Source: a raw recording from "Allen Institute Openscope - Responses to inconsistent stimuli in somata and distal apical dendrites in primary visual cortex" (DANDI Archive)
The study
Mice on a running disc were habituated to consistent visual sequences, then shown occasional inconsistent events during two-photon calcium imaging of primary visual cortex. Each mouse was imaged in one plane: cell bodies or distal apical dendrites of layer 2/3 or layer 5 pyramidal neurons.

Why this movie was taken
It is one of 50 sessions from 13 mice, collected to compare responses to pattern-violating stimuli across compartments and with experience. This is session 1 of 3 for awake, head-fixed male mouse 408021 (Cux2-CreERT2;Camk2a-tTA;Ai93, 95 days). Layer 2/3 cell bodies, 175 µm deep; GCaMP6f brightens when calcium rises with activity. One panel, 0.781 µm per pixel (field about 390 µm). The clip runs 0 to 47.58 s in 160 frames, each averaging 9 raw frames (about 0.3 s), so faster changes are blurred. Motion-corrected by the authors, lightly smoothed, fixed contrast. Images A, B, C, D then grey (0.3 s each) repeat every 1.5 s, first A at 1.0 s; an inconsistent image replaces D at 13.9 and 15.4 s. The mouse runs at about 26-29 cm/s until 8 s, slows, and is almost still from about 10 s; pupil diameter falls from about 0.79 to 0.51 mm by 38 s, then is briefly larger. The clip may be uneventful.

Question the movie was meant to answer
Does fluorescence of individual cells change over the clip, and is any change related to the images, the inconsistent images, running or pupil size?

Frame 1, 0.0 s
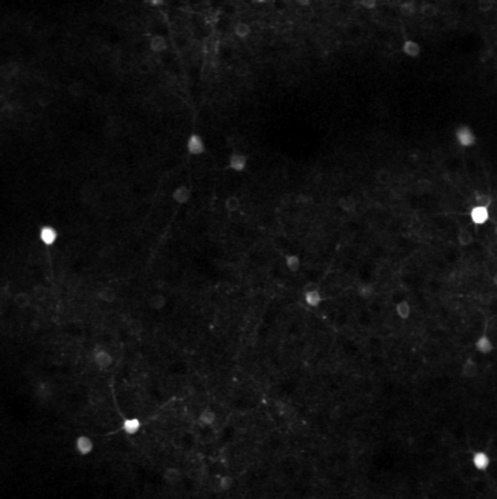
These are layer 2/3 pyramidal neurons of mouse primary visual cortex, carrying GCaMP6f in the excitatory cells where Cux2-driven Cre and the Camk2a-driven activator combine. They receive image-driven input relayed through layer 4 and local recurrent input at basal and proximal dendrites, and feedback from higher areas largely at apical tufts above this plane. Spikes open voltage-gated calcium channels, and the sensor brightens for some hundreds of milliseconds. In other mouse V1 work, layer 2/3 firing is sparse, and locomotion and arousal change its gain. The experiment asks whether a learned A-B-C-D sequence, and images that break it, change these cells' activity.

No sequence image has appeared yet, and the mouse is running with a wide pupil, so this is an aroused baseline. Most somata are dim rings around a dark nucleus, as expected of a sensor largely excluded from the nucleus and of low calcium. A few are bright throughout, and several of these, such as the lower-left cell in the close-up, show their proximal dendrites. These could be firing, but high expression or sensor filling the nucleus would look the same in one frame; only a later fall or rise can tell. The dark band in the upper field is probably shadow from an overlying vessel, so weak signal there need not mean silent cells.

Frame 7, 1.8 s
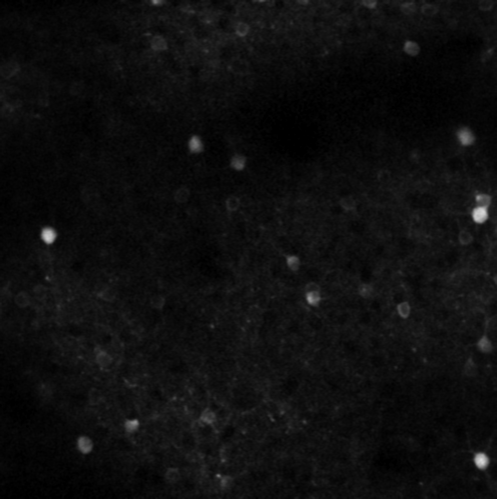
Several layer 2/3 neurons are coming down from activity that preceded the first image. The lower-left cell that showed its dendrites loses them by about 0.3 s, while its soma fades gradually over the whole interval. That settles the earlier doubt for this cell: much of its brightness was calcium, not expression alone. A pyramidal neuron at the left end of the dark band peaks at 0.3 s and then shows the same order, with its long processes gone by 0.6 s. Thin dendrites probably clear calcium faster than the soma because they have more membrane per volume. Faint neighbouring rings stay in place, so a focus shift is a less likely explanation. A hot spot and branches near the lower edge, probably from a cell out of plane, flash at 0.6-1.2 s.

After A appears at 1.0 s, a cell touching the bright right-edge neuron brightens by 1.2 s. The central cell, and more weakly two cells bordering the dark band, one on each side, recover together by 1.5 s after fading. This timing fits input driven by A or B, but these last three were also bright before any image, so spontaneous firing during running remains possible. Repeats are needed.

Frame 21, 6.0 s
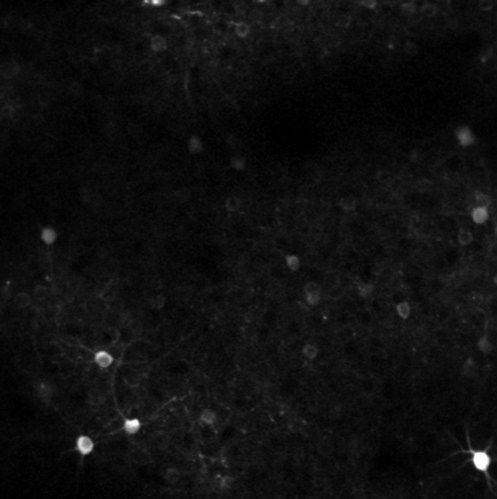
A new set of layer 2/3 neurons fires in brief bursts, and part of that firing already repeats at the same point in the sequence. In the lower-left trio, the middle cell lights its dendrites at 3.0 s and again at 6.0 s, both during B. The two cells bordering the dark band that recovered at 1.5 s rise together again at 4.5 s, also during B. A few repeats cannot exclude chance, but input driven by A or B is plausible. At 6.0 s all three of the trio brighten together. The uppermost had been a faint ring and now fills its dendrites, so its dimness was low activity, not missing sensor.

Other cells follow no such timing. The neuron touching the right-edge cell recovers by 4.5 s but is dim at 6.0 s, again during B. The lower-edge branches and their hot spot relight from 2.4 s, in grey, and from 4.5 s, during B. A long process with a bright segment flashes past the trio at 2.1 s. By 5.1 s, around D and grey, the lower-right neuron lights its dendrites and a tangle of branches flashes in the lower left. Running stays fast, so it does not explain which cells fire when.

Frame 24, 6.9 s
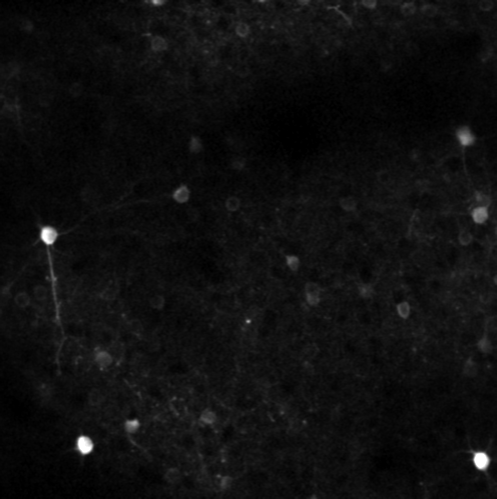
Activity passes to other layer 2/3 neurons, and the lower-left trio separates. The uppermost cell fades steadily to a dim soma and the middle one loses its dendrites, while the lowest brightens further by 6.3 s, during C, and stays bright. That weakens the idea of one shared input driving all three; the lowest probably fired additional spikes.

By 6.9 s, in grey just after D, the left-edge neuron jumps from moderate to bright, lighting about 100 µm of dendrite in one frame. Back-propagating spikes, probably a burst, would explain soma and branch rising together, though 0.3 s averaging hides where the signal began. A neuron to its right, faint at 6.6 s, brightens alongside it. The neuron below the dark band lights its dendrites earlier, by 6.3 s, and they then fade while its soma stays bright.

A small spot with a faint branch flashes at 6.6 s, possibly a dendrite crossing the plane. These staggered onsets during steady running favour cell-specific activity, but one cycle cannot exclude preferences for C or D.

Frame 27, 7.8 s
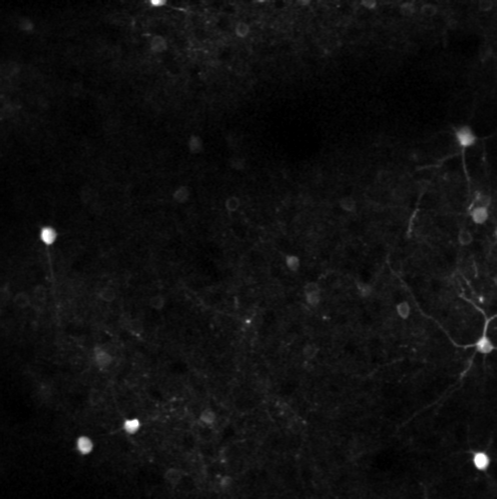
Layer 2/3 activity turns over again. The middle cell of the lower-left trio fires anew: by 7.5 s its soma jumps and at least three dendrites light up, then the dendrites dim by 7.8 s while the soma stays bright. It burst around B at 3.0 and 6.0 s too, so it has now fired at the same point in three of four cycles and is the best candidate for sequence-locked firing. At 7.2 s the lower-left tangle flashes again and the uppermost cell of the trio flickers up with it, while the lowest dims.

During C, at 7.8 s, a dim neuron lower on the right edge lights dendrites reaching about 100 µm in several directions, and its soma roughly triples in brightness in the same frame. That fits a short spike burst propagating back into the dendrites, though 0.3 s averaging hides which compartment rose first. The neuron below the dark band, near the right edge, relights its branches too.

The left-edge neuron's dendrite fades under a bright soma, while its former partner dims by 7.5 s. Running is still fast, so slowing cannot explain these changes.

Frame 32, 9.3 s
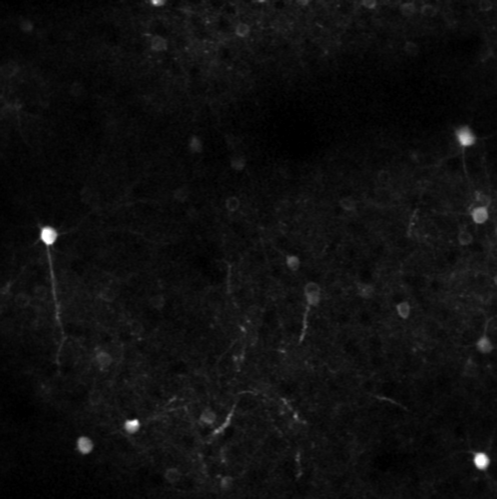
As the mouse begins to slow, layer 2/3 firing keeps moving between cells rather than falling together. The lower right-edge neuron's burst ends quickly: its dendrites fade by 8.4 s and its soma dims. It has not relit by 9.3 s, during the next C, so a reliable C response looks unlikely. The middle cell of the lower-left trio relights its dendrites at 8.7 s, around A, then loses them again by 9.3 s. This third successive cycle strengthens the case for A-B-locked firing, although rhythmic bursting could coincide.

By 9.3 s, during C, the left-edge neuron fires again, filling about 100 µm of dendrite and a side branch. Its earlier burst followed D, so no single image explains both. Arched branches to the right of the trio, beaded segments beside them and a process below a central ring-shaped cell brighten together at 9.0 s and strengthen by 9.3 s. Rising in step, they are probably dendrites of one out-of-plane neuron. The ring's own soma brightens modestly at 9.0 s, so the process could instead be its dendrite.

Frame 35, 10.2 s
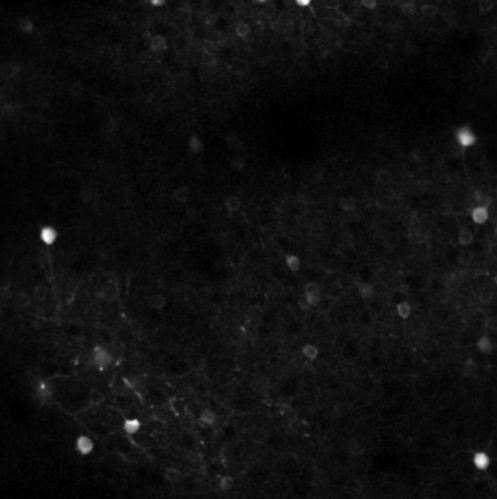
Even as the mouse comes nearly to a halt, layer 2/3 continues to recruit new cells, so these bursts do not need fast running. The earlier events decay: the left-edge neuron's dendrite fades under a bright soma, and the arched branches and the process below the central ring are largely gone by 9.9 s.

At 9.6 s, during D, a hazy, probably out-of-plane neuron in the upper left faintly lights its branches, a spot and its branch flash near the centre, and the neuron below the dark band relights its dendrites. By 9.9 s, in grey, dendrites light across the lower left, some meeting at a hazy spot, probably a neuron mostly out of plane. The long process with a bright segment, seen at 2.1 s, lights beside them, so several cells contribute. A top-edge neuron fires at the same time, lighting its dendrites. By 10.2 s, during A, a faint ring brightens strongly; it rose more weakly at 2.7, 5.7 and 7.2 s, each time during A-B. Together with the trio's middle cell, that makes a repeated response to the early part of the sequence plausible.

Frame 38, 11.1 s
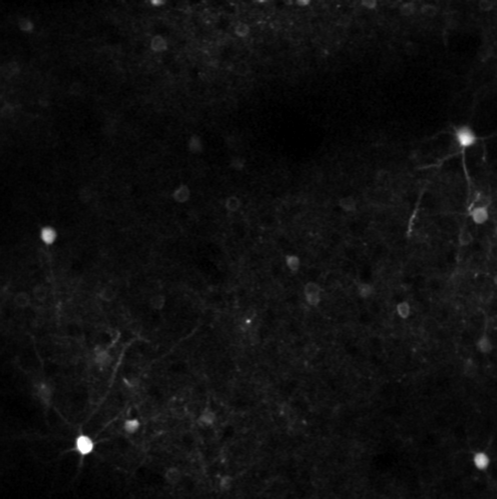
Layer 2/3 neurons burst strongly with the mouse almost still, so large dendritic calcium events persist after running stops. The middle cell of the lower-left trio lights its dendrites again by 10.2 s, during A, peaks at the soma around 10.5 s, during B, and fades by 11.1 s. This fourth successive cycle makes it the strongest A-B candidate, now across running and stillness.

The neuron below the dark band regains its dendrites at 10.8 s, during C, and fills more by 11.1 s. It also lit during C at 6.3 and 7.8 s, so C preference is worth testing, though not proven. The trio's lowest cell begins brightening at 10.8 s and by 11.1 s, during D, lights several dendrites, one about 100 µm long, probably through back-propagating spikes.

Meanwhile the lower-left tangle is mostly gone by 10.5 s, and the ring that brightened during A has faded by 10.8 s. A central spot and its branches flash at 10.8 s, possibly a dendrite crossing the plane.

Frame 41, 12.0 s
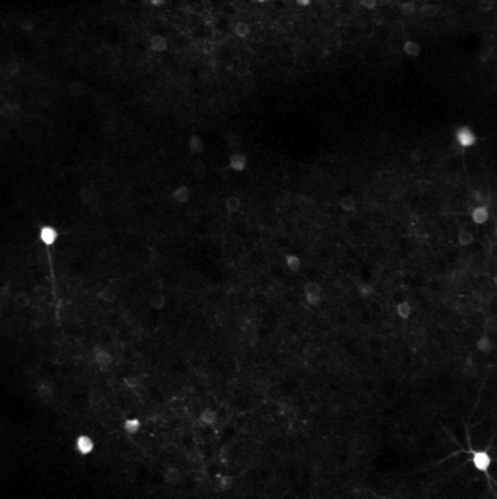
Individual layer 2/3 neurons keep bursting in turn while the mouse is almost still. The left-edge neuron lights its dendrite by 11.4 s, in grey, and peaks at 11.7 s, during A, with about 100 µm of dendrite lit. The dendrite then fades under a bright soma. Its 6.9 s burst also came in grey after D but its 9.3 s burst came during C, so its timing is not fixed.

At 11.4 s a process over 100 µm long flashes past the trio's middle cell with no clear soma, probably a dendrite of an out-of-plane neuron; a bright segment outlasts the rest. The middle cell brightens only modestly by 12.0 s, during B, so this fifth cycle gives weaker support for A-B firing.

Also by 12.0 s, the lower-right neuron fills several dendrites within one frame, and a faint cell bordering the dark band brightens. The dendrites of the trio's lowest cell and the neuron below the band fade before their somata.

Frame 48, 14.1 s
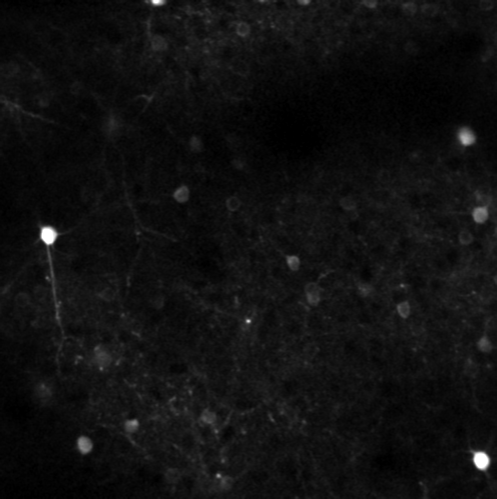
Layer 2/3 bursting stays staggered as the first inconsistent image arrives, with no population-wide surge by 14.1 s. Before it, the lower-edge arbor gives its longest event so far: its hot spot and beaded branches rise from 12.3 s and stay lit until about 13.8 s, across several images, as expected of continued spiking rather than one short burst. Lower-left hazy dendrites light alongside it at 12.3-12.6 s.

Under the inconsistent image the hazy upper-left neuron lights several branches together. An image-driven response is possible, but the cell was faintly active by 13.8 s and lit the same branches at 9.6 s under a normal D, so it does not need a broken sequence. The left-edge neuron also fills over 100 µm of dendrite, but its relighting began by 13.8 s. The central spot flashes too, as it has around C-D before.

The trio's middle cell rises modestly over A and B at 13.2-13.5 s, a sixth A-B cycle without a strong dendritic burst. The neuron below the dark band does not relight its dendrites during C, weakening its proposed preference. The process below the central ring and the arched branches return together at 13.5 s.

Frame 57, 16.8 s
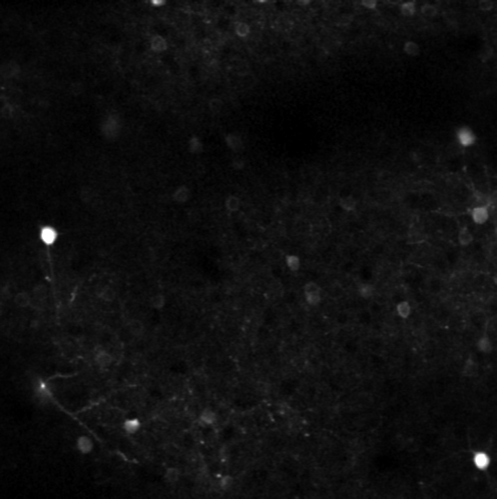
The second inconsistent image coincides with a brief, widespread recruitment of layer 2/3. At 15.6 s the hazy upper-left neuron, the left-edge neuron's dendrite, the neuron below the dark band, the arched branches with the process below the central ring, the central spot and the lower-edge hot spot brighten within one frame. Most rise weakly and have dimmed by 15.9 s. Neighbouring rings hold steady, so a focus shift is unlikely. The first inconsistent image drew no comparable response, so surprise alone does not explain it; the second may have matched more cells' preferred positions or orientations, or met a brief network fluctuation.

The upper-left neuron does respond under both, but its branches only dim at 14.4 s and relight from 14.7 s, before the second image. With its 9.6 s event under a normal D, this points to a cell active mainly around D, perhaps enhanced by the changed picture.

The left-edge neuron's dendrite is bright again at 16.2 s. The trio's middle cell skips the cycle at 15.0 s, then lights its dendrites at 16.2 s and peaks at 16.5 s, around A-B: its timing is consistent even though it misses cycles. An arbor below the centre fires at 15.0 s, and the lower-left hazy neuron by 16.8 s.

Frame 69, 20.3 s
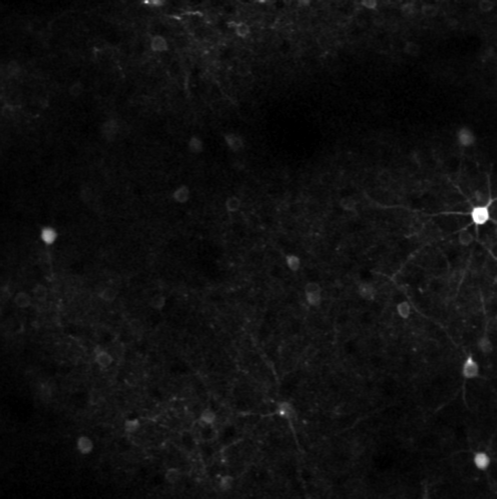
Layer 2/3 falls into a lull of about three seconds, then several neurons fire almost together, breaking the earlier turn-taking. From 17.4 to 19.8 s no large dendritic burst is evident: the lower-left hazy neuron loses its branches by 17.4 s, while the left-edge neuron decays slowly. The trio's middle cell dims without recovering at 18.0 or 19.2 s, during B and A, so it is now silent for whole cycles.

The bright right-edge neuron starts the burst at 20.0 s, during D, already lighting radiating dendrites, while the hazy upper-left neuron flickers under this normal D. By 20.3 s, in grey, a barely visible pyramidal neuron below the right-edge cell brightens too, strongest at the apex where a dendrite leaves. A partly out-of-plane neuron below the centre and branches near the top edge join them, while neighbouring rings hold steady, arguing against a focus shift.

The lull spans normal cycles, so D or its offset alone does not explain the burst. Shared recurrent or state-related input is plausible: in other work, still mice show slow, synchronous cortical fluctuations.

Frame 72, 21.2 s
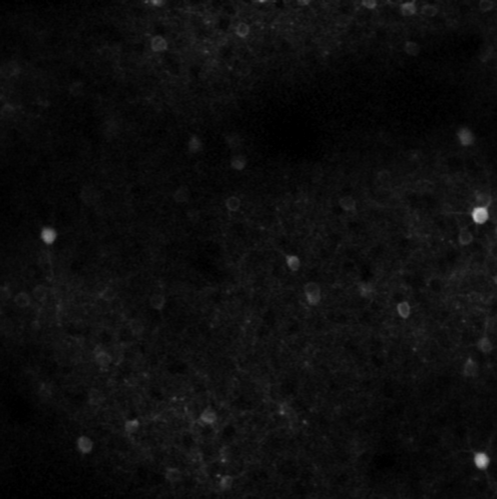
The near-synchronous layer 2/3 burst was brief, and these neurons do not keep firing strongly into the next sequence. By 20.6 s, during A, most dendrites of the right-edge neuron and its pyramidal neighbour have gone dark, along with the top-edge branches. The right-edge soma remains bright through 21.2 s, whereas the neighbour's falls almost to its earlier dimness by 20.9 s, its apex last. The right-edge cell probably fired more spikes and loaded more calcium, though sensor level could contribute. A small hot spot in the partly out-of-plane neuron below the centre outlasts its branches, then fades by 21.2 s.

Sparser recruitment resumes. By 20.9 s, during B, the cell bordering the dark band brightens with its partner across the band in the upper right, and a neuron at the top right edge joins them. The same pair rose together at 1.5, 4.5 and 12.0 s, each time during B. This return after a long gap favours image-driven input over chance for these two cells. No new broad dendritic burst appears, so the coordinated event looks like a short pulse of shared drive rather than a sustained active state.

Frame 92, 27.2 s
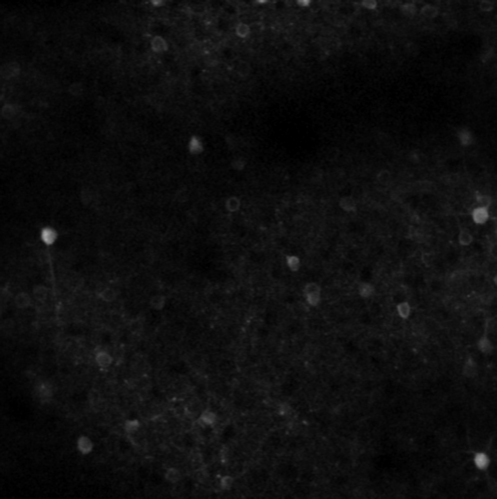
Layer 2/3 stays largely quiet for several seconds in the still mouse, then a second cluster of neurons fires. From 21.2 to 25.1 s the left-edge soma fades slowly, probably through sparse ongoing spiking or slow calcium clearance. Top-edge dendrites light at 21.8-22.1 s, in grey and A. The lower-left hazy neuron lights its branches from 24.5 s, during D, and the partly out-of-plane neuron below the centre follows at 25.1 s, during A. At 25.4 s, during B, the cell bordering the dark band and its upper-right partner rise together once more, keeping their B timing.

At 26.0 s, during D, the left-edge neuron fills over 100 µm of dendrite, while the pyramidal neuron at the left end of the dark band, the neuron below the centre and the lower-left tangle light within the same frame. A top-edge neuron with branching dendrites follows at 26.3 s. By 27.2 s their dendrites have dimmed more than their somata.

The 20.0-20.3 s event also began around D, but the next two cycles' Ds were quiet, so D is not sufficient. Mostly different cells take part this time; intermittent shared drive, perhaps linked to low arousal, remains plausible.

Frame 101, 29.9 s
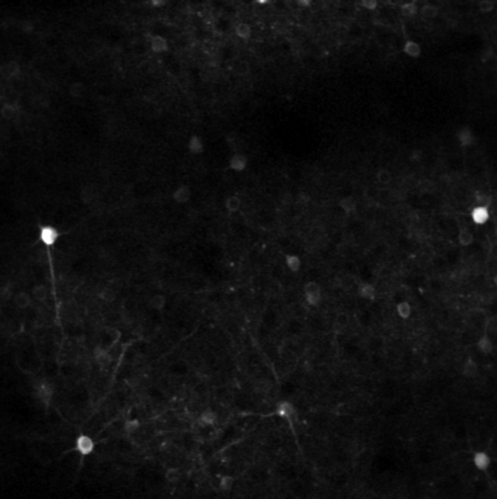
Layer 2/3 produces further multi-cell bursts in the still mouse. The bright right-edge neuron begins brightening at 27.5 s, during D. By 27.8 s, in grey, its soma is intense and its dendrites are lit for about 90 µm, probably by back-propagating spikes, while the lower-left hazy neuron flashes a spot and branches in the same frame. The right-edge branches have mostly dimmed by 28.7 s while the soma stays bright, so much calcium was loaded. This cell's previous burst, at 20.0 s, also began during D, so a D-related drive is worth testing, although it ignored most Ds.

The left-edge neuron relights at 29.3 s, in grey. By 29.9 s, during B, the lowest cell of the lower-left trio and the partly out-of-plane neuron below the centre fill their dendrites. The cell bordering the dark band and its upper-right partner brighten in the same frame, again during B, so the image may drive this pair even inside a larger cluster. The staggered onsets of the other cells, under D, grey and B, fit irregular shared drive better than one image.

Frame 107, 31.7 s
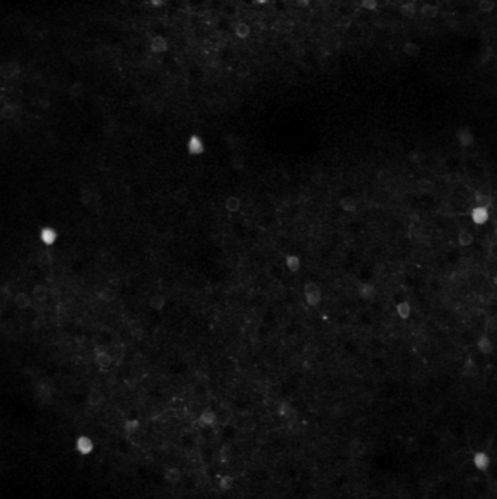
The layer 2/3 burst winds down in steps, and one more neuron then fires strongly. During C, at 30.2 s, the trio's lowest cell peaks with several dendrites lit, while the dim cells beside the dark band and in the upper right are already fading. The left-edge neuron and the partly out-of-plane neuron below the centre dim their branches at 30.2 s, then relight them together at 30.5 s, during D. That fits a second pulse of shared drive.

In grey at 30.8 s, the pyramidal neuron at the left end of the dark band begins to fire with its dendrites already lit, and by 31.1 s they extend for about 100 µm on either side of a brighter soma. They are nearly gone by 31.4 s under a still-bright soma, as expected after a short spike burst. By 31.7 s few dendrites remain lit. Activity clusters around grey again, but with successive onsets under B, C, D and grey, so no single image explains it.

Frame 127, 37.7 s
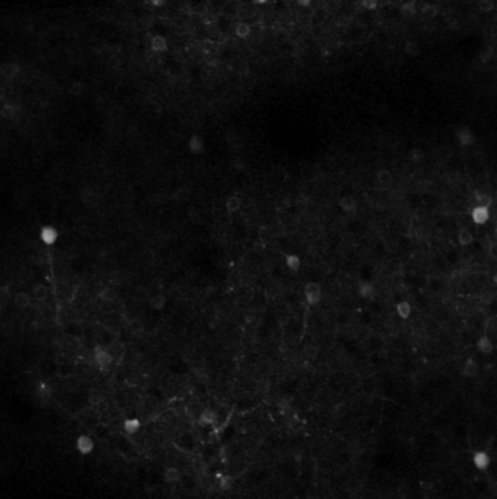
Layer 2/3 keeps bursting as the pupil nears its smallest, so these cells do not need high arousal to fire. The lower-edge arbor, silent in the earlier still period, lights the same hot spot and branches as at 2.4, 4.5 and 12.9 s: it rises from 32.3 s, in grey, and from 35.0 s, during D, and stays lit through A each time. This fits recurring drive with loose timing rather than a response to A.

Other cells follow their own timing. The trio's lowest cell bursts into its dendrites at 32.0 s. The right-edge neuron peaks at 32.3 and 33.5 s, while the left-edge neuron relights its dendrite at 34.1 s and again at 35.0 s. The trio's uppermost cell is brightest at 33.5 s. At 34.4 s, during B, the cell bordering the dark band rises with its upper-right partner, keeping their timing.

At 37.4 s, during B, the trio's middle cell fires for the first time in about 20 s and is already fading by 37.7 s. It resumes at the phase it held before its silence, so the stimulus rather than a private rhythm probably sets its timing. The arched branches and the process below the central ring light in the same frame.

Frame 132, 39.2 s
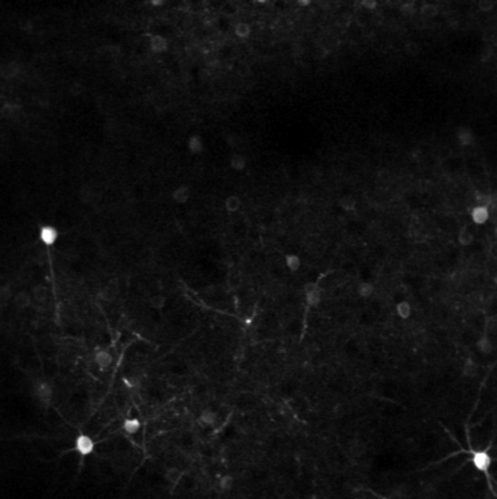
Layer 2/3 fires two clusters close together, as the quiet state is briefly interrupted. At 38.0 s, during D, the left-edge neuron fills its soma, its long descending dendrite with terminal forks and fine side branches, probably as spikes back-propagate. The lower-left hazy neuron and the lower-edge arbor light branches too, and most have dimmed by 38.6 s under a still-bright left-edge soma.

The trio's middle cell then bursts at 38.9 s, during B, one cycle after its last event, with the arched branches and central process alongside. By 39.2 s, during C, its lowest neighbour, the lower-right neuron and the central spot all light dendrites within one frame, and the process with the bright segment returns. The lower-right neuron had been silent for over 20 s. This is one of the broadest recruitments so far. Over 38-40 s the disc moves backward at about 4 cm/s on average and the pupil widens, so movement or rebounding arousal could supply shared drive, though two-second averages cannot order them.

The process by the central ring now shows on both sides of a soma that does not fill, and again lights with the arched branches, making a crossing dendrite likelier.

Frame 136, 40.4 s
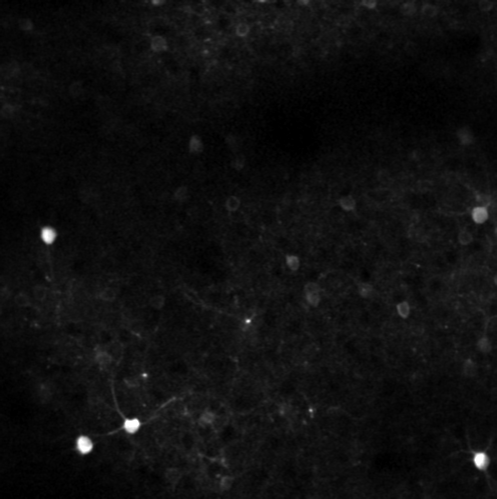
The layer 2/3 cluster decays, and then the middle cell of the lower-left trio bursts again. The trio's lowest cell shows soma and dendrites out of step: its soma is brighter by 39.5 s, while its branches weaken from 39.8 s and are nearly gone by 40.1 s. The lower-right neuron keeps only short proximal stubs. The process beside the central ring is gone by 39.5 s, whereas the central spot outlasts its fading branches, perhaps because it has more volume in the plane or still receives spikes.

The middle cell dims to 39.8 s, starts to show dendrites at 40.1 s, during A, and by 40.4 s, during B, has a bright soma and three lit dendrites. With its bursts at 37.4 and 38.9 s, that makes three successive B-timed events. Its timing matches the bursts of the first 17 s, so the cell is probably driven by A or B but misses many cycles. The Gabors' mean orientation varies between repeats, and in other work most V1 neurons are orientation-selective [PMC5039332], so some cycles may simply not suit it; changing arousal is another explanation.

No new cluster appears in grey at 39.8 s, so image offset is again insufficient. Two small spots light at 40.4 s, possibly dendrites crossing the plane.

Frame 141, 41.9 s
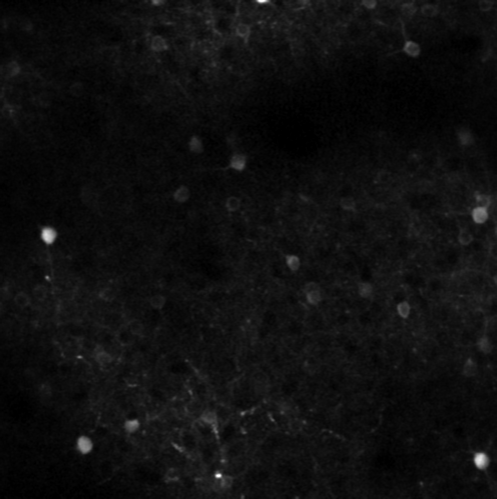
Layer 2/3 activity passes from the trio's middle cell back to the mostly out-of-plane lower-edge arbor. The middle cell's dendrites fade through 40.7 s, and its soma then declines. It does not relight by 41.9 s, as B begins, ending its run of three cycles.

The arbor is faint at 41.0 s, during D, and clear by 41.3 s, in grey, with its hot spot, a rising process and beaded segments scattered across more than 150 µm. It is the same pattern that lit at 2.4, 4.5, 12.9, 32.6 and 35.3 s, so these are probably thin dendrites of one neuron weaving through the plane. They are still lit at 41.9 s, longer than most dendritic flashes, which suggests continued spiking rather than one short burst.

The left-edge neuron's former partner rises by 41.0-41.3 s, then fades. By 41.9 s, during B, the cell bordering the dark band and its upper-right partner brighten together, both lighting proximal dendrites, while a top-edge cell also brightens. This pair has now risen during B at 1.5, 4.5, 12.0, 20.9, 25.4, 29.9, 34.4 and 41.9 s. An image-driven response explains such timing better than irregular shared drive, even though most cycles evoke nothing.

